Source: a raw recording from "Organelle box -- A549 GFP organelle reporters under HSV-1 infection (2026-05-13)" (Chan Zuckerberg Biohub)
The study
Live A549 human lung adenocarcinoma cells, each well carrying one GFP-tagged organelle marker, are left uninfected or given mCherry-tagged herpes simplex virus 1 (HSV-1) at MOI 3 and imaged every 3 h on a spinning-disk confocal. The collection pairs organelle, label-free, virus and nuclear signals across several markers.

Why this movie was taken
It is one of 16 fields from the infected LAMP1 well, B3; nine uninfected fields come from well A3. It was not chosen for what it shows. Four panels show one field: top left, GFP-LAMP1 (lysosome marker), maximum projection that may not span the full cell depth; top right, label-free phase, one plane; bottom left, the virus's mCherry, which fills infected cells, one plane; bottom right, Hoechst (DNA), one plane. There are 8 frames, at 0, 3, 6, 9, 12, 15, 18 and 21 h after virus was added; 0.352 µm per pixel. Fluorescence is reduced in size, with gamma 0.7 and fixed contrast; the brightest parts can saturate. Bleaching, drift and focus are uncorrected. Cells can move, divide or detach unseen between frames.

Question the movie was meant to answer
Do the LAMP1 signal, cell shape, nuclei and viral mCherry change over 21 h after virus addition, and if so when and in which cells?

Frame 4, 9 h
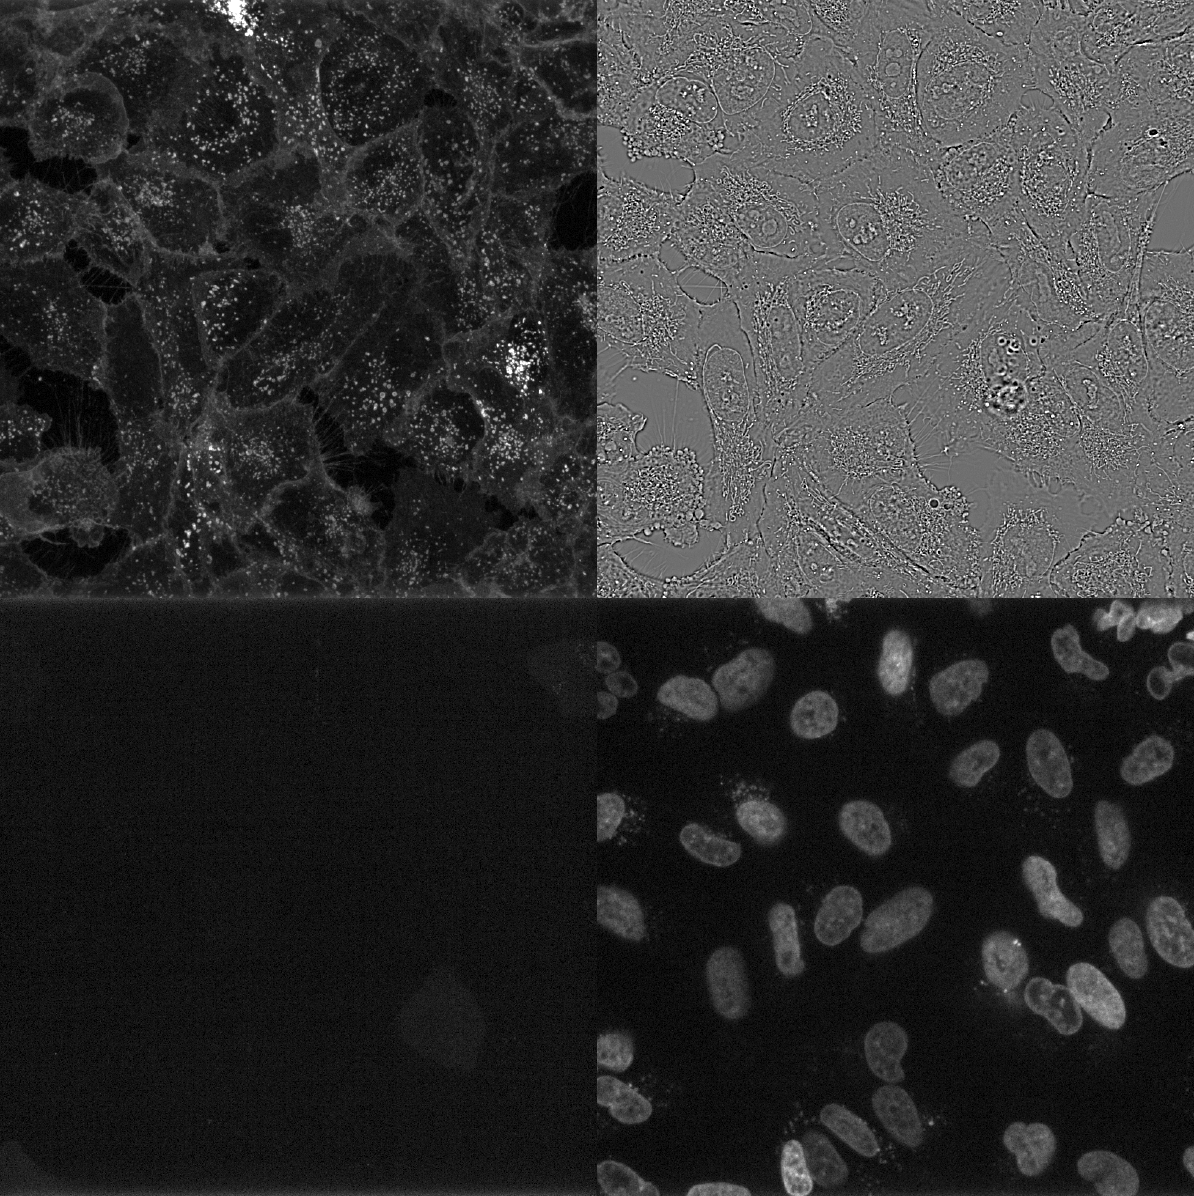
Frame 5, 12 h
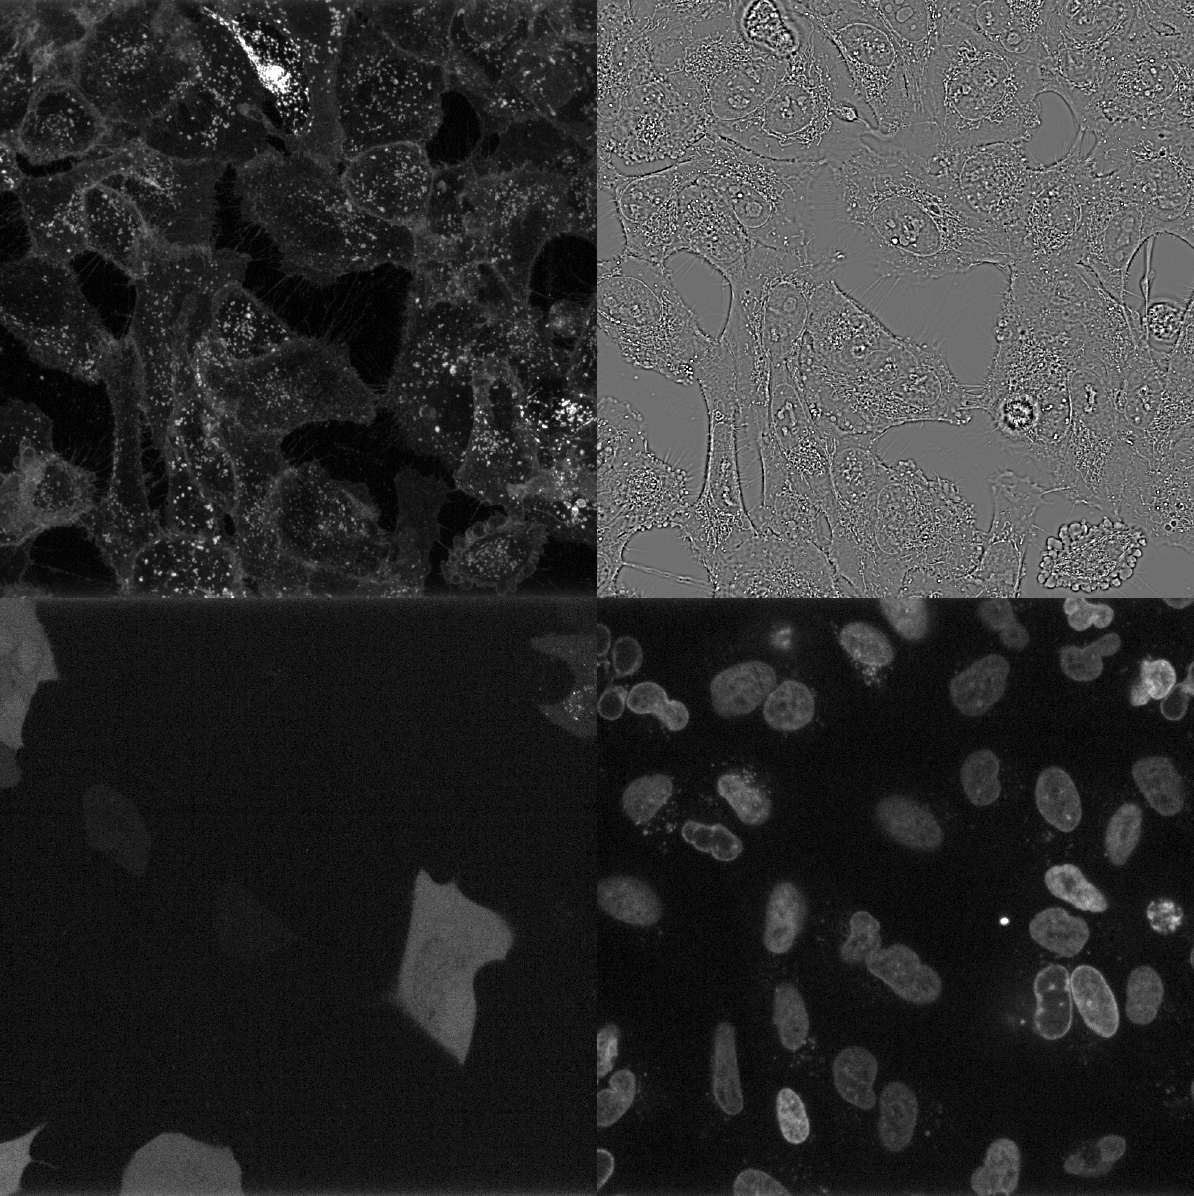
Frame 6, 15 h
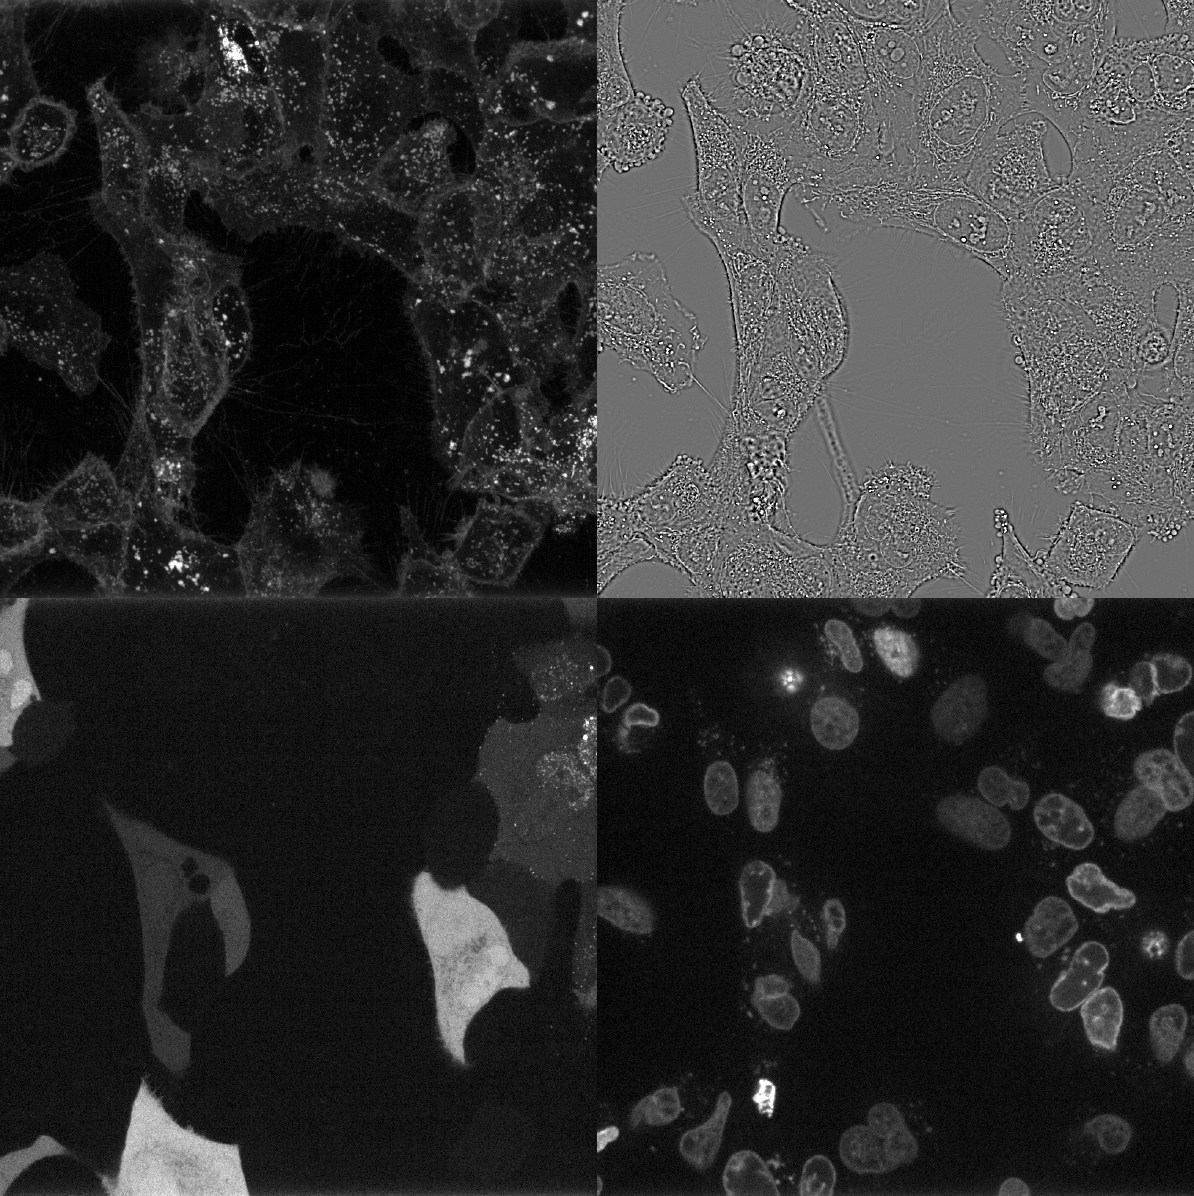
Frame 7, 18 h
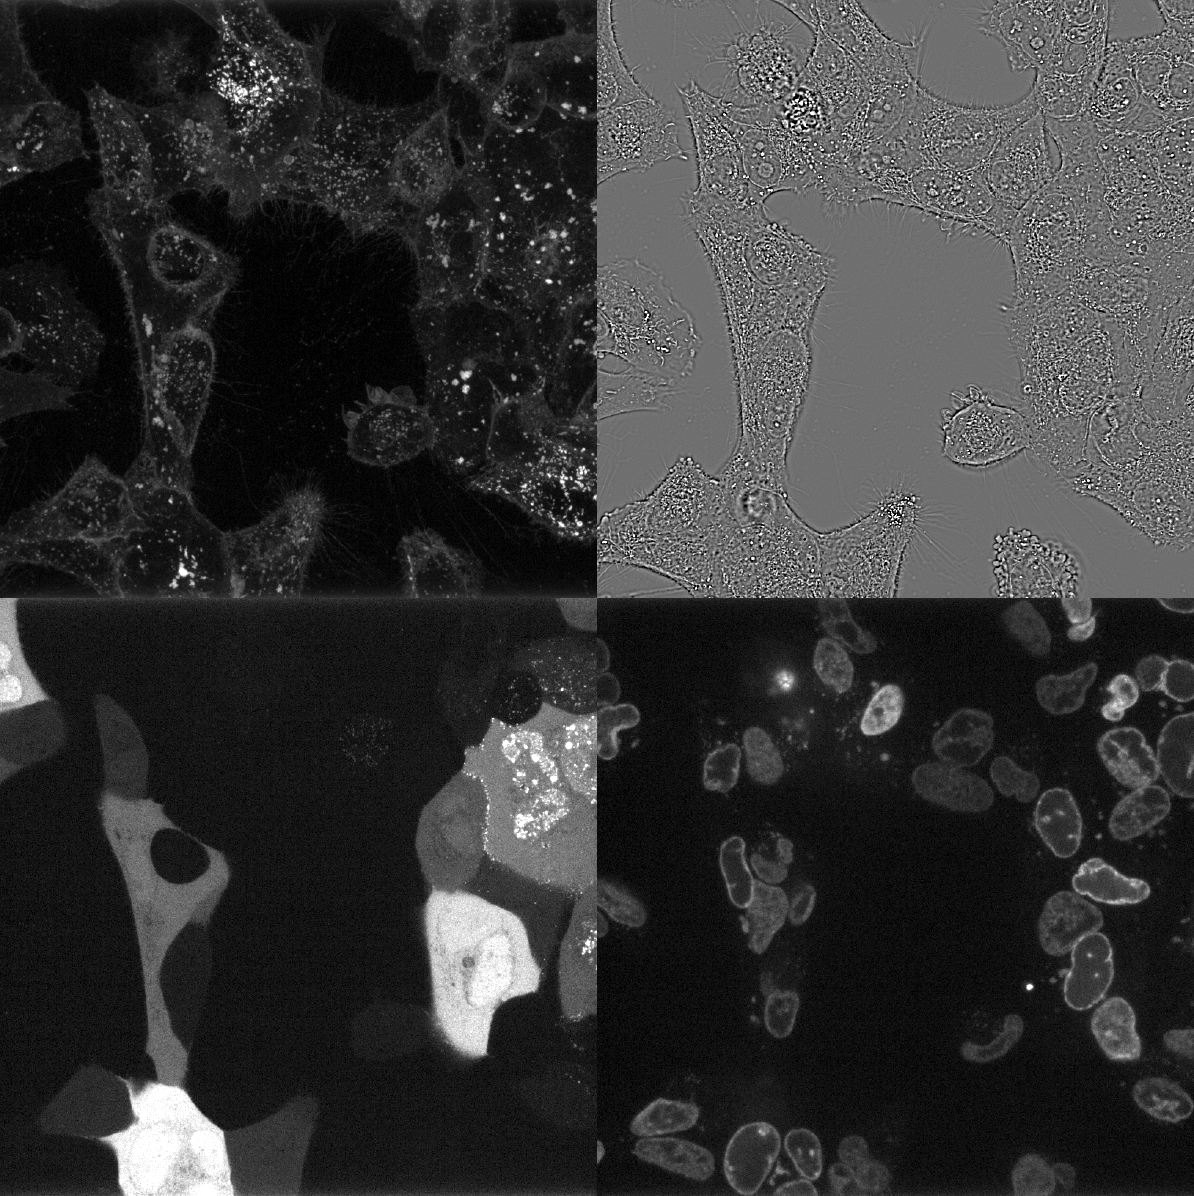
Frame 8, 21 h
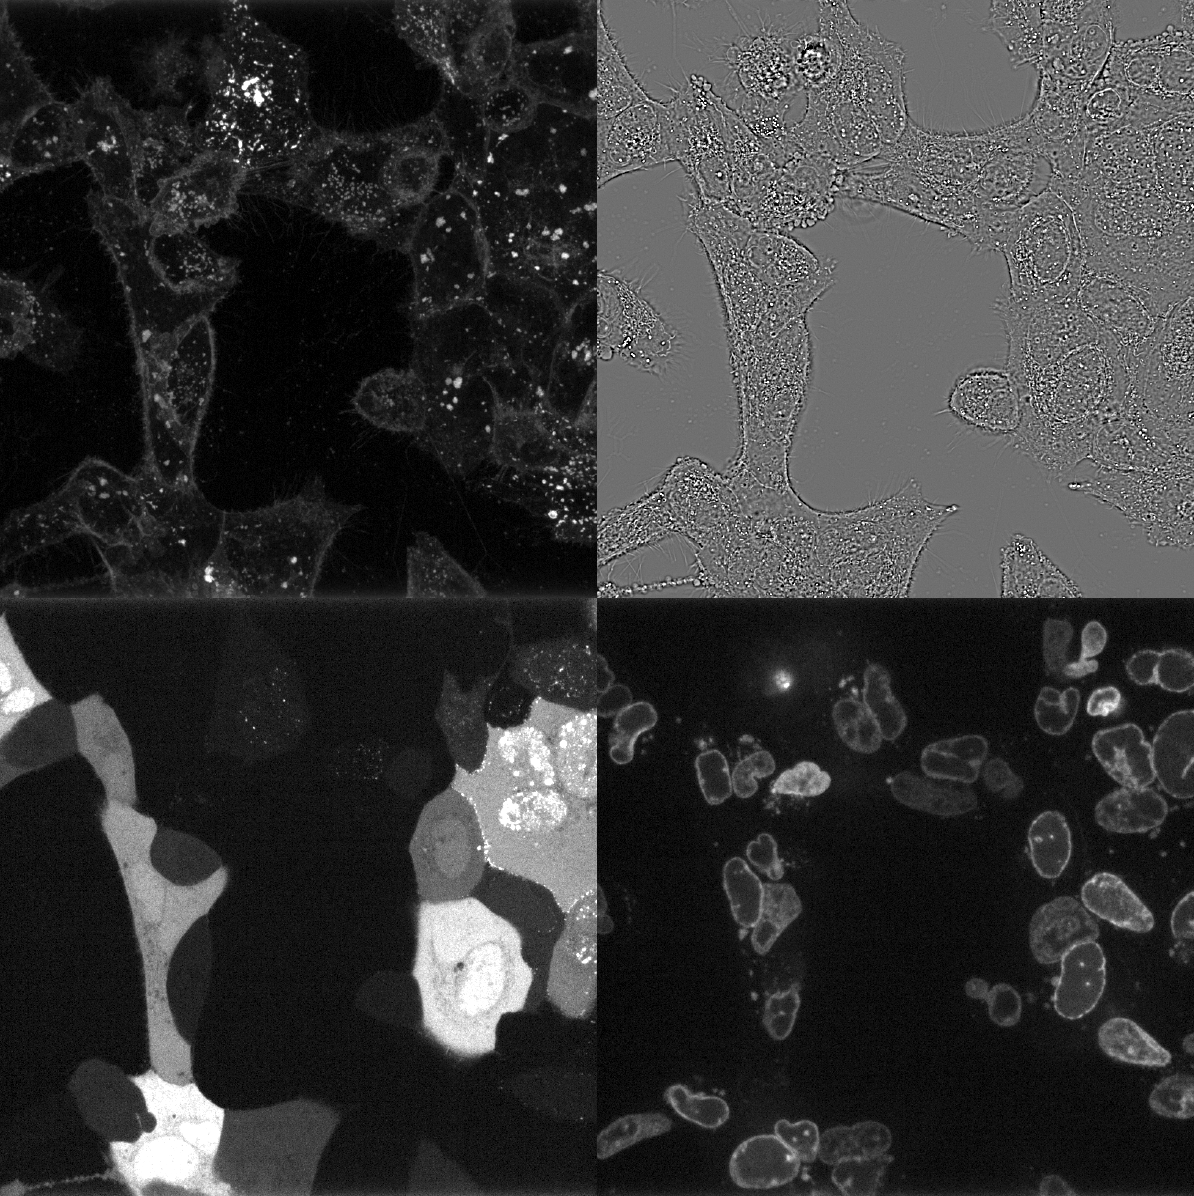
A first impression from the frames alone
Two viral reporter patterns that do not follow expression level: nuclear puncta in modestly expressing cells, diffuse fill in the brightest cells. The upper-right cells carry mCherry puncta over their nuclei while diffuse signal is still low. These become large bright clusters by 18-21 h. The earlier and brighter cells fill evenly and show no comparable nuclear clusters, though saturation at the end could hide some. Amount of protein or infection age alone therefore does not explain the puncta. The background says only that mCherry fills infected cells. Possible causes are a mixed virus stock, such as free mCherry plus a capsid-fused form, cleavage of a fusion protein, nuclear aggregation, or two courses of infection. Capsid-tag aggregation is known from other work; its role here is inference.

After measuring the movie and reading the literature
Red herpes reporter: clumped or smooth by cell
In one well of herpes-infected cells, 13 of 20 followed nuclei kept the virus's red marker smooth while 3 held it in dots, 1 went from smooth to dots and 3 were unclear, and because dotted and smooth nuclei overlap in brightness, brightness alone does not decide the pattern; why is untested, as the virus's tag is not stated.

The two patterns are real, but their cause cannot be tested here: the record does not name the reporter construct, and stock sequence, clones, staining and raw stacks are unavailable.

Of 20 nuclei followed while red for at least three frames in four infected fields, 13 stay smooth, 3 are punctate, 1 passes from smooth to punctate and 3 are unclear (scored by eye, not blind). Counting shorter and hand-placed nuclei, about 10 in about 7 cells are punctate. They occur in the main field, B3_4 and B3_9, not in sparsely infected B3_0. None of 450 uninfected nuclear observations exceeds a spot score of 27. All infected fields are one well.

In the main movie an upper-right nucleus carries dots from 9 h and stays between 71 and 83 from 12 h, on a linear 0-1000 scale. Nuclei sharing one cytoplasm below it become brightly clustered, reaching about 590-700, so 'modestly expressing' holds only early. The nucleus beside the gap starts at 23, reaches 552 unsaturated at 15 h and stays smooth. A B3_9 nucleus is smooth and unsaturated from 9 to 21 h, reaching 608.

Brightness overlaps between patterns at 40-80 and at about 440-610, so level alone does not decide. Measurements against this must be weighed: all 13 automatic observations at 150-300 are smooth, and relative spot score falls with level (correlation -0.65, partly noise). Nuclei above about 800 saturate and cannot be judged. Added full-strength dots were detected in 3 of 4 trials, quarter-strength dots in none, so weak dots may exist in smooth nuclei.

Could the display have made it? mCherry is one plane, not a projection, so projection cannot create the dots. A single plane, reduced size and 3 h sampling could hide small, out-of-plane or brief dots in smooth nuclei; they cannot produce large nuclear clusters. Bleed-through from GFP-LAMP1 is excluded (correlation about 0).

The preferred inference, about even odds, is a reporter attached to a nuclear-assembling viral protein, plausibly VP26, with cells differing in aggregation. A mixed stock is the main rival. Neither early particles nor automatic edge dots support the capsid reading, and chromatin margination does not separate the patterns. The switching B3_4 nucleus speaks against two fixed classes.

Nearest in print is PMC3432071, opened: fluorescent VP26 aggregates in nuclei by tag, cell type and stage; PMC4664988 adds mixed phenotypes of such viruses. What remains new is only the live count of neighbours with an unnamed reporter. The use is a caution: mCherry pattern and brightness are not a uniform stage marker in these four fields.

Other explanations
1. Mixed stock (fusion plus free or cleaved mCherry, or genomes with altered expression): about 30% as the main cause; may coexist with the best explanation. For: smooth and punctate nuclei overlap in level; mixed phenotypes of capsid-fusion viruses are printed. Chromatin-marginated nuclei without red at 21 h (11 of 31 infected; the cutoff also passes 2 of 58 uninfected) would fit non-fluorescent genomes, or merely delay. Against: MOI 3 should co-infect many cells; one nucleus switches. Untested.
2. One common course by infection age: about 10%. For: the switch and growth with time. Against: a B3_9 nucleus is smooth and unsaturated for 12 h after first red; four nuclei have dots when first seen red (two in the upper right of the main movie, two in B3_9). True infection times are unknown.
3. Level alone: under 5%. Against: overlap near 40-80 and 440-610. For: the -0.65 correlation and 13 of 13 smooth at 150-300.
4. Saturation hiding clusters: under 5% as full cause; it does prevent judging nuclei above about 800, and weak puncta are not excluded.
5. Single plane or 3 h sampling missing puncta in smooth nuclei: about 5%. mCherry is one plane, so out-of-plane or short-lived dots could be missed; repeated frames of the same nuclei make this unlikely for all 13.
6. Bleed-through or debris: under 3% for nuclear dots; likely for some dim dots elsewhere.

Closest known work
Nearest: PMC3432071 (opened, passages). Fluorescent VP26 HSV-1 makes nuclear aggregates, often without capsids, depending on tag, cell type and infection stage; one mRFP-VP26 strain aggregates late. Same: nuclear clusters that grow with time. Differs: known constructs; the passages read do not compare live neighbours at overlapping level. Left as new: only the live counts of smooth, punctate and switching nuclei with an unnamed reporter.

PMC4664988 (opened, section 4.2): review. VP26 fusions (mCherry in PRV included) gave mixed plaque phenotypes, suspected compensatory mutations and expression-dependent aggregates. Differs: mostly PRV, plaques and fixed nuclei.

PMC5977239 (opened, passages): says earlier fluorescent VP26 viruses aggregate and some reverted to non-fluorescent; its own HSV-2 shows dots without aggregates.

PMC12716837 (opened, passages): eYFP-VP26 puncta at 16 h, cells at differing stages; cryo-fixed.

PMC6570482 (opened, passages): live ICP4-YFP passes from diffuse to foci as its level rises; strong heterogeneity. Differs: other protein, and pattern follows level.

PMC7948757 (opened, passages): staged reporters show mixed stages at one time.

PMC10374626 (not opened; abstract only): single-cell HSV-1 heterogeneity.

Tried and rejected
- Automatic edge-dot count: a fixed threshold also picks up the bright edge of the smooth cell; did not support egress.
- Red particles at 0-6 h as a test for a capsid tag: no clear excess; sensitivity unknown.
- Margination census for non-fluorescent virus: cannot exclude delay.
- Margination ratio as a separator of patterns: ranges overlap.
- Puncta injection: one of four trials uninformative; quarter strength undetected.
- Automatic segmentation and linking split or swap some overlapping nuclei (for example punctate nuclei of the shared cytoplasm), so the counts are approximate.
- Searches for two reporter patterns in one infection found no paper showing this in live neighbours.

